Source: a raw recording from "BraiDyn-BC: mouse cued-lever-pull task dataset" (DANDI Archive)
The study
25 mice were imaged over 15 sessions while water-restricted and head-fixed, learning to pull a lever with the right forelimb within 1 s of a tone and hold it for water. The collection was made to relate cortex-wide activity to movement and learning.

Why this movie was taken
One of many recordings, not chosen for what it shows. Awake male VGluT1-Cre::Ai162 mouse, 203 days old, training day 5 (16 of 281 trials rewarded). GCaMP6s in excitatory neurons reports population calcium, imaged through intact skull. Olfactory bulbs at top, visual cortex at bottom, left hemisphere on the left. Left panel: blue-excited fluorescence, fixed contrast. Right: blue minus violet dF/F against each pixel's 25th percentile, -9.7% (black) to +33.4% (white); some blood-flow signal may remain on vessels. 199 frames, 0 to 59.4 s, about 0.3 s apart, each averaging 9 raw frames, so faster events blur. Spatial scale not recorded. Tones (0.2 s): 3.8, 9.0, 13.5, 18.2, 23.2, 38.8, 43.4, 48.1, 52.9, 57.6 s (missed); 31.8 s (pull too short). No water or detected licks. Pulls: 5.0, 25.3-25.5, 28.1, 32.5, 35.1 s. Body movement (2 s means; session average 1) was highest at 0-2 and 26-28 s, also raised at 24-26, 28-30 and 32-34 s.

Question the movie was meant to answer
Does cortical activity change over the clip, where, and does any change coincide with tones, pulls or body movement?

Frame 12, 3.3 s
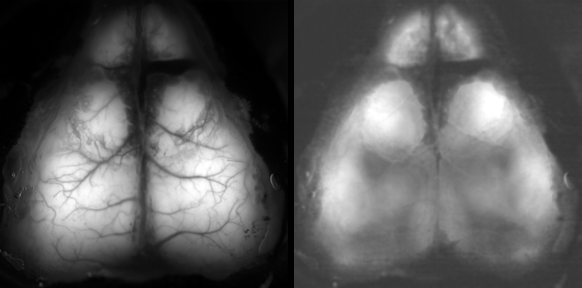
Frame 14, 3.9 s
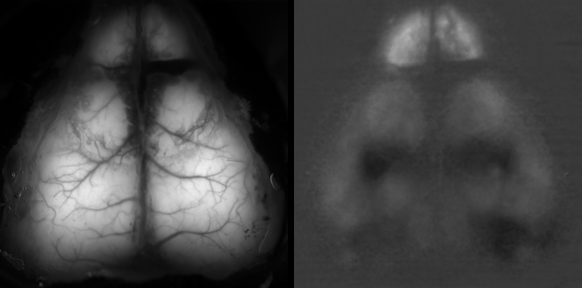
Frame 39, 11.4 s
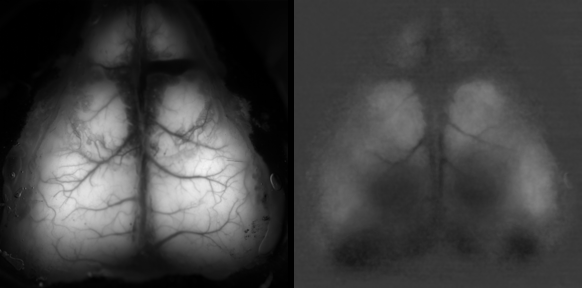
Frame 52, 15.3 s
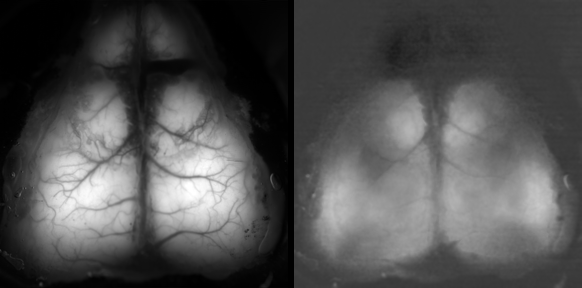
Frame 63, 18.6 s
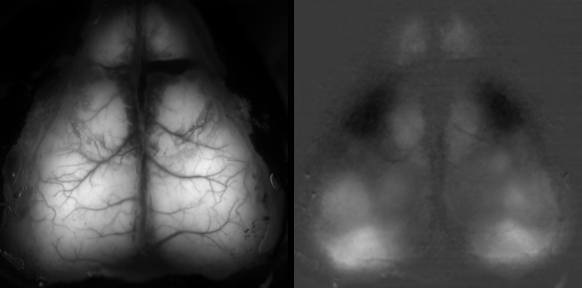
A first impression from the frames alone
Frontal surges cluster shortly before tones, and tone timing appears to depend on lever stillness. Many frontal-lateral surges fall about 0.5-1.5 s before a tone: 3.3 before 3.8, 7.8 before 9.0, 12.9 before 13.5, 16.8 before 18.2, 38.1 before 38.8, 52.2 before 52.9 and 56.1 before 57.6 s. Tones follow missed tones at about 4.5-5.2 s. After pulls at 5.0, 28.1 and 35.1 s, the next tone comes 4.0, 3.7 and 3.7 s later, as if the task waits for a still lever. This gives two readings the notes do not separate. Neurons may anticipate a fairly predictable tone, so the post-tone frontal fall is the end of a build-up. Or the task may simply select still periods, in which frontal surges are common. Surges at 14.7, 19.5 and 54.3 s come after tones, so the link is not strict.

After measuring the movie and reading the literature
Frontal surges before tones: mostly task timing
In one minute of brain imaging, activity at the front of a mouse's cortex was higher just before than just after 10 of 11 task tones, but the task gives its tones only after the lever has been still for 3–4 seconds, so this clip cannot tell expectation from recovery after the last event, a drop caused by the tone, or chance.

The decisive test could not be run: this movie has no still period of comparable length that ended without a tone. What follows is therefore seen timing with an untested cause.

The mouse was mostly not doing the task: it missed ten of eleven tones and never licked. Frontal motor and lateral somatosensory cortex nevertheless surged repeatedly, by up to 30% dF/F, in both hemispheres together. These are not imaging faults; left and right agree at r=0.99 and uncorrected fluorescence follows at 0.90. They belong to stillness: frontal signal averaged 7.0% in still 2 s bins and about zero in moving ones.

The first reader made two claims. The first, that tones wait for a still lever, is right but is simply the task: a random 3–4 s interval, extended by another 3–4 s after any pull. All 17 measurable gaps in four awake movies last 3.4–4.0 s.

The second, that surges cluster before tones, is partly borne out. Frontal signal was higher just before than just after 10 of 11 tones. That beats jittered tones (p<0.001), shifted traces (p=0.005) and, narrowly, tones simulated from the task rule (p=0.033; 0.04–0.05 for the mean difference). Counting surges gives nothing firm: 7 of 17 precede a tone where 5.8 are expected (p=0.34), and 6 of 8 still-period tones have a recent surge where 42% would by chance (p=0.065). The largest value in each gap falls anywhere from 29% to 102% of the way through.

Does the mouse anticipate? Time to the next tone and time since the last event differ by almost nothing here (gap SD 0.14 s). In the other awake mice, frontal signal rose in 7 of 7 gaps ending in a tone and 5 of 16 ending in a pull, which favours a tone link, but at matched times after the last event the difference vanished. Those samples are small and those mice were engaged, so anticipation is weakened, not excluded.

Nor is a tone-evoked drop excluded. In four of the seven listed surges at most 24% of the fall was complete before the tone; in three, 75–96% was.

My leading account, inferred at about 45%, is spontaneous frontal activity of the still state, recovering after each event and loosely aligned to tones by the task's rule. A two-photon study reached a similar conclusion for pre-stimulus ramps in visual and parietal cortex. The source paper describes pull-aligned, not pre-tone, activity. Averaging 0.3 s per frame blurs which side of the tone a fall begins, and one minute of a 30-minute session may be unrepresentative. All 281 trials, using the random 3–4 s draw to separate elapsed time from time to tone, would settle it.

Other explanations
A. Anticipation of a fairly predictable tone: about 12%. For: 8 of 10 gaps rise toward the tone here and 7 of 7 in other awake mice, against 5 of 16 pull-ended gaps there. Against: 16 of 281 trials rewarded, no licks, 10 of 11 tones missed; phase 0.29–1.02; peaks at 14.7, 19.5, 45.3, 54.3 s off-phase; no difference at matched elapsed time.

B. Chance alignment of about 14 large surges with 11 quasi-regular tones: about 20%. For: peak counts p 0.34 and 0.065; post hoc windows; one minute. Against: 10 of 11 sign count, jitter and circular p 0.001–0.03.

C. The tone itself (or arousal by it) lowers frontal activity: about 18%. For: at 3.3, 7.8, 12.9 and 38.1 s, only 0, 17, 12 and 24% of the fall was complete in the last frame ending before the tone, and the drop follows at once. Against: at 16.8, 52.2 and 56.1 s, 75–96% was complete before it; almost no drop at 13.5 and 43.4 s and a rise at 52.9 s. Choosing surges near tones favours seeing this.

D. Aberrant GCaMP-line events or optical artefact: about 3%. Surges are broad, bilateral and 0.4–2.6 s wide; the authors report no aberrant events; 0.3 s averaging cannot resolve brief ones.

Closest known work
Nearest: PMC13496207 (opened, passages): pre-stimulus ramps in visual/parietal neurons reflect recovery and elapsed time since the last stimulus, not prediction. Same ambiguity; differs in area, two-photon method and passive stimuli with deliberately varied intervals.
PMC12307678 (opened): the dataset paper; gives the exact interval rule; pull-aligned, not pre-tone, activity.
PMC9671502 (opened, passages): wide-field imaging in mice before self-initiated pulls with a 3 s lockout; motor cortex inhibition from about 5 s before pulls. Similar method and rule; no tone.
PMC13738511 / PMC13746218 (opened, abstract text only available): resting cortex-wide rotational phase at a randomly timed cue predicts the pull. About ongoing state at cue time, no cue anticipation. Whether it uses this dataset was not visible.
PMC5604087 (opened, passages): epileptiform events in some GCaMP6 lines; used for rival D.
Left as new: only that in one clip frontal signal was higher before than after 10 of 11 mostly missed tones, cause untested.

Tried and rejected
Frame repeats, clipping, background drift, left-right disagreement: none explains the surges. Visual, medial and olfactory-bulb ROIs: no significant pre-post effect (jitter p 0.37, 0.20, 0.80); lateral cortex does show one (p 0.003). Visual cortex rose descriptively toward the tone. Peak counting: not significant. Event-aligned comparison of tone- and pull-ended gaps favoured tones but early windows overlapped earlier pulls; matching elapsed time removed it. Aligning to previous event versus tone could not discriminate. My earlier reading that falls generally precede the tone was too strong: true for 3 of 7 listed surges, not 4 of 7.
Processing: each frame averages 0.3 s, so tone-relative times are uncertain by up to 0.3 s and the frame containing a tone mixes before and after; this can blur rival C but cannot create a 1.5 s pre-post difference at 10 of 11 tones. The 25th-percentile baseline is a constant per pixel and cannot create timing. Violet data were not separately available, so blood-flow residue is not fully excluded. The excerpt is 11 of 281 trials and could be unrepresentative.

